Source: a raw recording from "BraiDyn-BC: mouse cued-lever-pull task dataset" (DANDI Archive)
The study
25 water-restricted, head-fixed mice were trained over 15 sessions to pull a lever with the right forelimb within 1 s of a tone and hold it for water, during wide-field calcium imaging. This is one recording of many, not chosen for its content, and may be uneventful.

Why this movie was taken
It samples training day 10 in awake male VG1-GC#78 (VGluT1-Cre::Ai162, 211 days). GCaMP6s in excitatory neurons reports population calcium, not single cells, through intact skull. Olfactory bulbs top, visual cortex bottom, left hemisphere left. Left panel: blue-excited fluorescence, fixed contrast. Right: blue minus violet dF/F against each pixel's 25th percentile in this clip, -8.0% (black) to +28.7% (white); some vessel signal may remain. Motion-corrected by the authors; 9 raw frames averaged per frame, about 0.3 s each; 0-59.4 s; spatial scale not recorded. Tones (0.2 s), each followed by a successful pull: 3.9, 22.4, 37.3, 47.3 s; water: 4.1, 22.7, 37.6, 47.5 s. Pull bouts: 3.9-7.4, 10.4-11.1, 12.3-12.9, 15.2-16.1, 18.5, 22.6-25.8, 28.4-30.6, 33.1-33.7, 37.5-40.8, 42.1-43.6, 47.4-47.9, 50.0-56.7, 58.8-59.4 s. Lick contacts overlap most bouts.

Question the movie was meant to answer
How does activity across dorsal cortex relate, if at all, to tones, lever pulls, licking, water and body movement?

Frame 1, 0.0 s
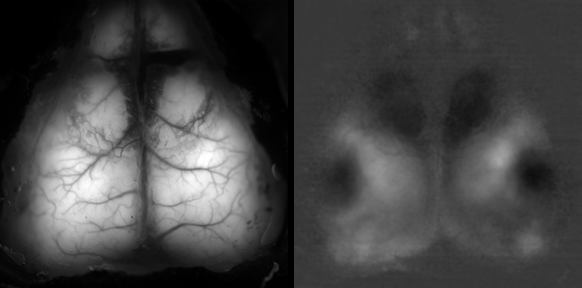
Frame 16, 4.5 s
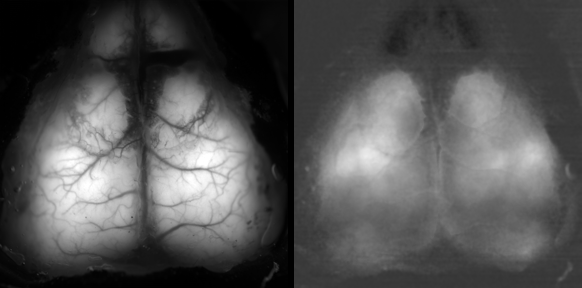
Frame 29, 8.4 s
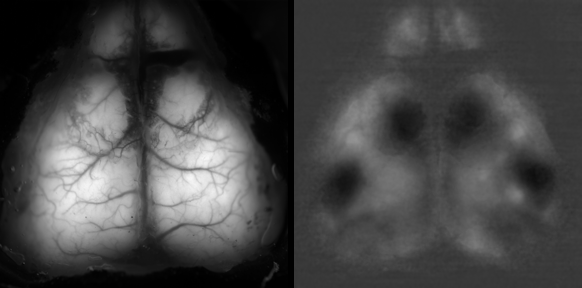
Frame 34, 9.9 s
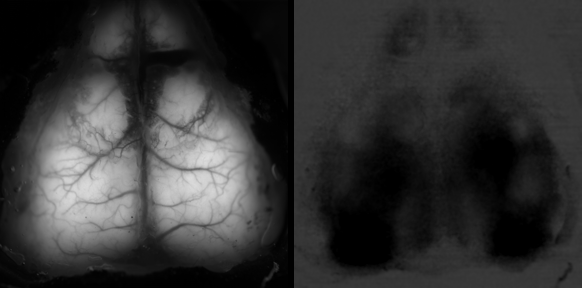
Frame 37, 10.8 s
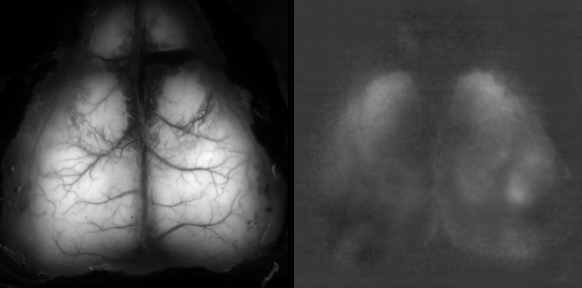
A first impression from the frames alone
Medial frontal and lateral whisker-like cortex act as one module that opposes the central body patches. The same four islands often change together, with either sign. They are dark while central cortex is raised at 0.0, 8.4 and 44.1 s. They are raised, or least depressed, while central cortex is low or only weakly active at 15.3, 54.3 and 58.2-58.5 s. The frames therefore suggest two competing networks, not one global response with regional delays. Frontal and whisker cortices are known to be strongly interconnected, so switching between whisking and body-engaged states is a plausible inference. The coupling is not absolute: at 32.1 s medial frontal cortex is raised with dark lateral cortex, and at 49.2 s a medial frontal strip is raised beside lateral troughs. The blood-flow correction also deepens some troughs.

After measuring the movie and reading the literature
Frontal and whisker-like cortex linked, weakly opposing body cortex
In five of six one-minute movies, from three of four mice, two distant pairs of cortical patches rise and fall together beyond the shared signal, but they do not oppose the limb/trunk patches between them in absolute terms; in this movie they do so only relative to the rest of cortex, and some dark spots come from the blood-flow correction.

Whisking was not available and no atlas was applied, so whisker identity and a switch between whisking and body states remain untested.

The reader's module holds in five of six movies, from three of four mice. In the main movie frontal and lateral islands correlate at 0.86, and at 0.82 after removing central and rest-of-brain signals, against a shift maximum of 0.20; uncorrected blue gives 0.76. It holds in each half of the clip, after high-pass and behavioural regression, and in both other sessions of this mouse. One mouse, VG1-GC#105, lacks it wherever the regions are placed nearby, and VG1-GC#51 shows it weakly.

The opposition is weaker than described. Raw frontal-central and lateral-central correlations at zero lag are positive in all six movies, and frames with the islands and centre on opposite sides of their medians are rarer than chance in all six. Of the dark examples, most of the 8.4 s trough and half of the 0 s trough come from the violet subtraction; at 44.1 s the islands are above baseline. The bright cases at 15.3 and 58.5 s survive in blue, but only 5 of 199 blue frames meet that criterion.

Global regression inflates the negative values, because the centre shares 88% of its variance with the global mean. It is not the whole story: with the centre left out of the mean, the main movie still gives -0.35 (blue -0.36), beyond its null. That went against my first reading. No other movie passes in both channels: two pass in one channel, the rest movie and VG1-GC#87 do not pass, and VG1-GC#51 is strongly positive. Some lagged negatives also exceed the null in blue in VG1-GC#87 and marginally VG1-GC#105.

Both rise at 44 of 48 pull onsets across five lever movies; islands peak first in 32, tie in 9 and follow in 7. The centre stays active longer. I infer a shared movement-related rise with different durations, but the centre is not a simple delayed copy, since past and future island activity predict it equally poorly (19% and 17%).

The nearest known work I opened is PMC5328594: a bilateral barrel-motor network in wide-field GCaMP. The source text already notes fast frontal recovery and slower limb recovery. What would be new is only the relative opposition, clear in one movie and unreplicated.

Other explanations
1. Competing networks switching between whisking and body engagement: 0.2. For: main-movie opposition relative to a C-free mean, corrected and blue; opposite frames at 15.3 and 58.5 s. Against: raw M-C positive in 6 of 6; relative opposition beyond null in both channels in 1 of 6, and positive in VG1-GC#51; whisking never measured.
2. Blood flow or correction makes the whole pattern: 0.08. For: most of the 8.4 s and half of the 0 s trough; violet alone shows F-L|C,G 0.77 and F-C|G -0.54 in main, partly meeting the reader's refutation test; in the rest movie violet M-C|G without C is -0.67, and F and L violet correlate with blue at 0.68 and 0.46 at zero lag. Against: blue alone has the coupling, SD 3.2 against 1.2-1.3%; in main C, violet follows blue inverted by 0.9 s (r -0.90); violet M-C|G without C is only -0.18 in main.
3. One global response with delays, no module: 0.05. Against: F-L survives all partialling in 5 of 6 movies. For: VG1-GC#105 fits it.
4. F-L link is just lever or lick drive: 0.02. Residual 0.89; present at rest.

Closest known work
Nearest, opened by keyword: PMC5328594. Wide-field GCaMP; barrel neurons' spikes map onto barrel and motor cortices of both hemispheres, specific relative to hindlimb, a consensus network also seen in seed-pixel maps with global fluctuations subtracted. Same: bilateral barrel-frontal module. Differs: spike-triggered or seed maps, no lever task; no opposition claim in passages read. Left as new: only the unreplicated relative opposition in this one movie.
PMC10592480 (opened by keyword): limb areas strongly active in locomotion, anterior lateral frontal little changed. Differs: locomotion, other frontal area.
PMC10120783 (opened by keyword): M2 connectivity rises at locomotion start; likely barrel nodes rise modestly. Differs: wheel or treadmill.
PMC5938399 (abstract only): barrel layer 2/3 projects densely to whisker M1/M2.
PMC4923135 (abstract only): global regression may introduce spurious negative correlations; human fMRI.

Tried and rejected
Corrected, blue and violet; partialling C and G; G without C; shift nulls; split halves; ROI grids; high-pass; behaviour regression; lags; past/future prediction; onset counts; frame counts; second components. Rejected: C as delayed copy of F/L; opposition as purely a global-regression product in main. Could not run: whisker alignment, atlas, full sessions.
Could averaging or excerpting produce it? The 0.3 s frames blur leads to ties (9 to 17 of 48) but cannot create zero-lag coupling between separated islands. The 25th-percentile baseline sets what looks dark, not correlations. Scattered light is unlikely at 80-90 px with uncorrelated cortex between (inference). One-minute excerpts limit precision: see halves. Half the movies are one mouse; violet is rebuilt from 8-bit panels; ROIs lack an atlas.

